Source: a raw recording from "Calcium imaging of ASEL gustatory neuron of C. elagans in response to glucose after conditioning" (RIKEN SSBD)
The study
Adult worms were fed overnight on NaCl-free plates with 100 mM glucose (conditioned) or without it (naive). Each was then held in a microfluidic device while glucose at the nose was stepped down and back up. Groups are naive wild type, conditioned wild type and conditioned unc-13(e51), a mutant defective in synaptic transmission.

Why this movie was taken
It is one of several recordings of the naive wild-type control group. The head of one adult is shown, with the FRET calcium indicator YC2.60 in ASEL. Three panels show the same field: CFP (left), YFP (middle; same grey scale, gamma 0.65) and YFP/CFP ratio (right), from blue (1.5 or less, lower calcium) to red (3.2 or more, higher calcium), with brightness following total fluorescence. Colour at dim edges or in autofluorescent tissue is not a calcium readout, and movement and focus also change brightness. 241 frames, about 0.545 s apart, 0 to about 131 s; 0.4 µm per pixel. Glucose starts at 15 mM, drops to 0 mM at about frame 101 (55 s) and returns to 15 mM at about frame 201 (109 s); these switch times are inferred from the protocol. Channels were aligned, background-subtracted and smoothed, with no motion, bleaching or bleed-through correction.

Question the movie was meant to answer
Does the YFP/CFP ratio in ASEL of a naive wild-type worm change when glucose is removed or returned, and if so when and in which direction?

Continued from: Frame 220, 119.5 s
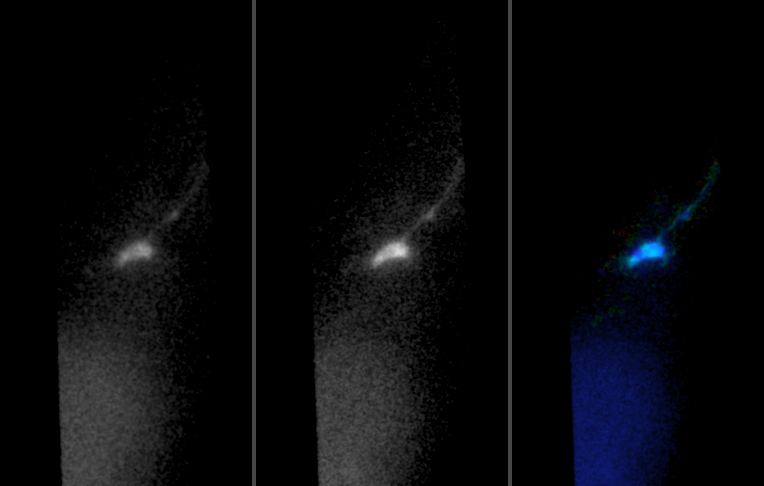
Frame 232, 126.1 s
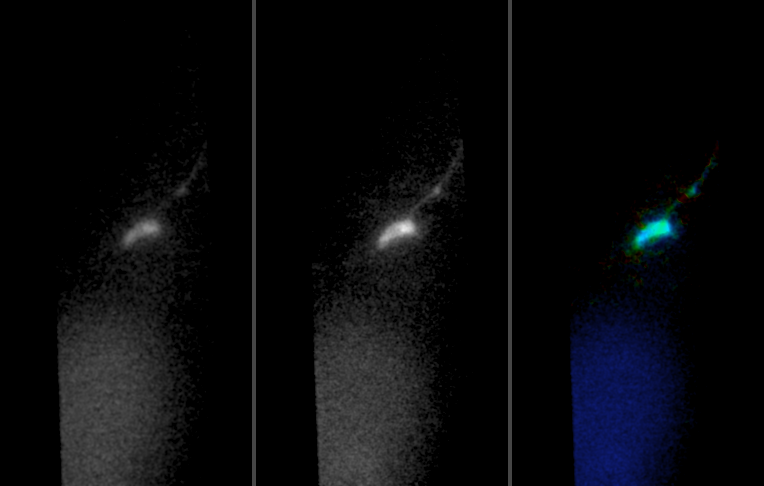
ASEL fires a brief, modest calcium rise about 13 s after glucose is due back. Its cell body stays in the lower part of the scale through 121.7 s, reaches the middle by 122.8 s, then eases to lower-middle values by 126.1 s, still above where it began. CFP dims as YFP stays bright or brightens slightly at the jump, as calcium binding to YC2.60 would produce, and the dim dendrite's ratio rises too.

The worm's head edges toward the nose side with the jump. But the ratio stays raised after the head draws back at 123.9 s, and keeps falling as the head moves furthest forward by 126.1 s. This weakens the suggested link between forward movement and ASEL activity.

A short burst of voltage-gated entry probably ended quickly, leaving pumps to clear the calcium. A delayed response to glucose return is possible, but the lag and the earlier unscheduled rises make spontaneous activity or synaptic input at least as likely.

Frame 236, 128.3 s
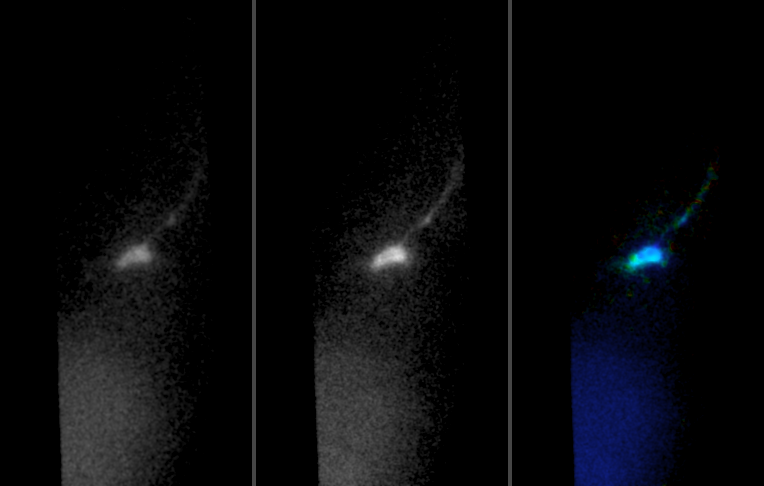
ASEL is clearing the last of its small calcium rise and is back near low calcium about 19 s after glucose is due to return. The cell body's ratio holds at lower-middle values through 126.6 s, drops by 127.2 s and is in the lower part of the scale at 127.7-128.3 s, close to where this rise began. CFP brightens slightly while YFP is nearly unchanged, which fits calcium leaving YC2.60, though on so small a step movement or focus could contribute.

The worm's head edges forward until 126.6 s and then draws back as the ratio drops. The decline had already begun during forward movement, so withdrawal alone does not explain it. The slightly higher ratio at the end of the cell body away from the dendrite is unreliable while the head moves.

Entry has probably fallen back to a small residual level, with pumps finishing recovery within about 5 s of the high point. So brief a signal shows no sustained excitation by returned glucose, but its trigger remains unresolved.

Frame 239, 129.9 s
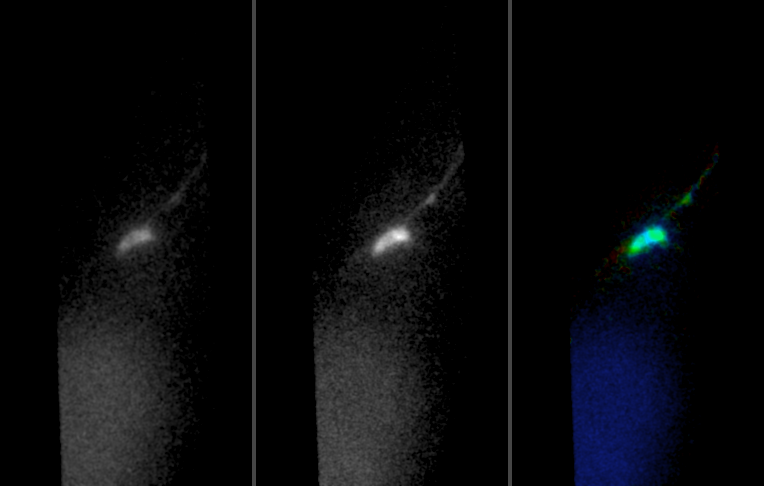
ASEL probably begins another small calcium rise about 20 s after glucose is due back, so the low level at 128.3 s was only a brief pause. The cell body's ratio climbs from about 1.8 to 2.0 by 128.8 s, peaks near 2.15, still below the middle of the scale, at 129.4 s and eases slightly by 129.9 s. YFP brightens at first while CFP dims, as expected when YC2.60 binds calcium. The dendrite's ratio also rises, though its dim signal flickers.

The worm's head hardly moves as the ratio first climbs, then shifts toward the nose side by 129.4 s. Movement therefore cannot explain the onset, but may raise the later ratio at the trailing end of the cell body.

Weak voltage-gated entry has probably resumed. Two small bursts within about 7 s suggest irregular spontaneous activity or synaptic input more than a single response to glucose return, although a delayed effect on excitability remains possible.

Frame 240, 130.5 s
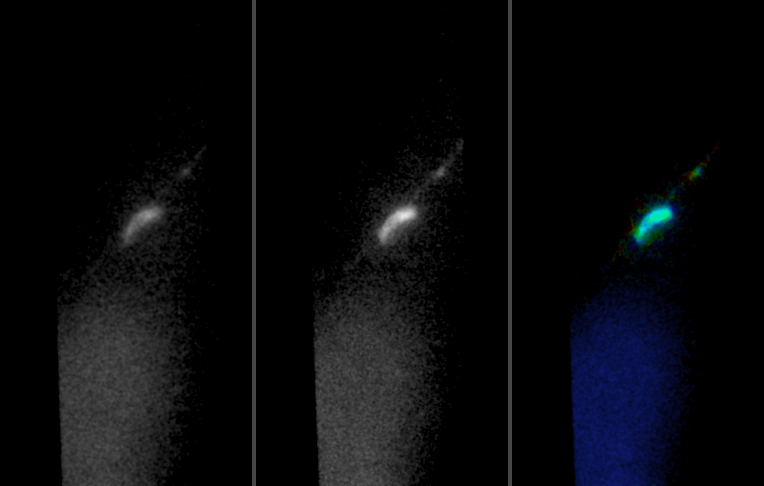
ASEL's latest small calcium rise stops growing: the cell body's ratio eases only slightly, to about 2.0, in the lower-middle of the scale and still above the low level at 128.3 s. This half-second change is within flicker, so calcium entry and pumping are probably near balance rather than recovery being established. The worm's head slides clearly toward the nose side and the cell body tilts, yet the ratio does not climb, so forward movement does not necessarily raise ASEL's ratio.

The recording ends about here with ASEL still fluctuating. In this worm, calcium rises strongly at glucose removal and shows no prompt rise on glucose return, where it falls slightly while already recovering. Comparable large rises near 5 and 98 s came without a scheduled step, so this worm alone could not rule out coincidence. But three other naive worms also rise within about half a second of removal, while their other large rises come at scattered times. The removal response is therefore probably real, on top of spontaneous activity or synaptic input.

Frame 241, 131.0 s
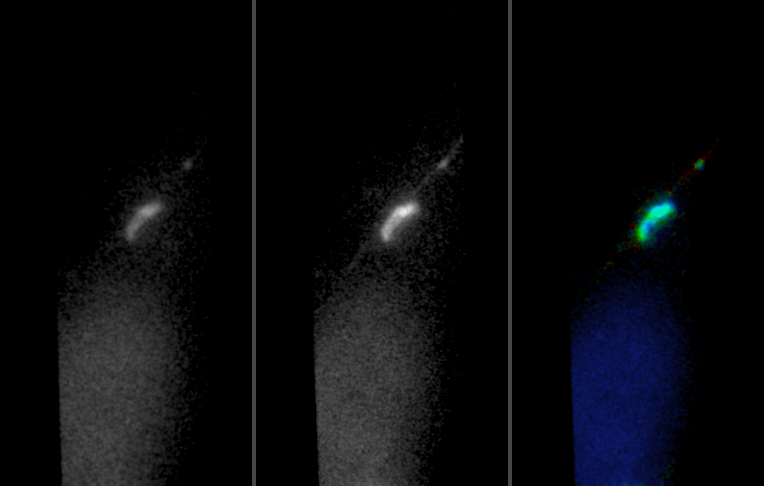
ASEL shows no clear net calcium change in this last half second. Most of its cell body stays at about 2.0, in the lower-middle of the ratio scale, so the small rise that began at 128.8 s has neither grown nor cleared, and weak calcium entry probably still roughly matches pumping. The ratio becomes more uneven, higher at the end away from the dendrite and along one edge, and lower in a small patch inside. The worm's head is still edging toward the nose side and the cell body's outline shifts slightly, so channel mismatch probably explains this pattern better than local calcium entry. CFP and YFP totals are both nearly unchanged.

The recording therefore ends with ASEL slightly above the low level of 128.3 s, about 22 s after glucose is due back. This leaves the earlier conclusion unchanged: no prompt rise on return, and a rise on removal that, because other naive worms share its timing, is probably a response to the solution change despite this worm's unscheduled activity.

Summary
ASEL is a taste neuron whose cilium samples the nose environment. Its depolarisation probably opens voltage-gated calcium channels, and pumps then clear the calcium. In YC2.60, calcium binding dims CFP and raises YFP/CFP. ASEL began at low calcium (ratio about 1.75) under presumed 15 mM glucose, but rose strongly from 2.7 to 6 s with no step scheduled. It fell quickly to about 2.2, then fluctuated weakly between 1.9 and 2.4 until about 49 s. It settled near 1.8 just before the step. Calcium jumped at 55.1 s, at the inferred glucose removal, peaked near 2.9 at 57-58 s, and declined slowly to just below mid-scale by 86 s. Without another scheduled step, it rose again from 88.4 s, peaked at 98-100 s and fell quickly. The decline continued through the inferred glucose return at 109 s, reaching the opening level by 116-119.5 s. Small rises came at 122.8 and 129 s, and the recording ended slightly above the low level. Head movement distorted local ratios but did not explain the large changes.

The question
Yes for removal, less clearly for return. YFP/CFP rises when glucose is removed: it is about 1.85 at 54.6 s, jumps at 55.1 s and reaches about 2.9 by 57-58 s. Comparable large rises at about 5 and 98 s had no scheduled step, so this worm alone could not exclude coincidence. But three other naive worms also turn upward within about half a second of 55 s, so a response to the solution change is very likely. After glucose return the ratio falls, from 2.05 at 109.2 s to 1.9 at 110.8 s and 1.75 by 119.5 s, with no prompt rise; the small rise at 122.8 s lags by about 13 s. ASEL was already recovering, so this fall cannot be credited to glucose here. One other naive worm, steady beforehand, falls at return; two show no clear break. No mock switch was seen, so glucose is not separated from osmotic or flow effects.

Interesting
1. ASEL produced large calcium rises near 5 and 98 s without a scheduled step. Two of three other naive worms also have unscheduled rises, at scattered times, so light onset at a fixed delay is a poor explanation. A conditioned unc-13 worm lacks large ones yet still rises at removal, which hints that synaptic input drives the unscheduled rises but is not essential for the step response. I am confident of the rises, not their cause; that is one worm with a different history. Test with constant-glucose and mock-switch recordings, and naive unc-13 worms.

2. Calcium fell halfway in about 18 s after removal, but in 5 s or less after the unscheduled rises. Other naive worms took about 5, 10 and 18 s after removal, and 3-6 s after unscheduled rises. Glucose absence alone does not slow clearance, since the fast fall at 100 s happened without glucose; removal probably prolongs channel opening. Confidence is moderate. Test by fitting decays over repeated steps, with bleaching and motion correction.

3. Some rises, as at 35 and 89 s, accompanied forward head movement, but about half of the forward slides, such as those near 41, 46, 59 and 124 s, brought none. A motor-related input is possible; confidence is low. Test by correlating tracked head movement with the ratio, using a calcium-insensitive FRET control and paralysed worms.

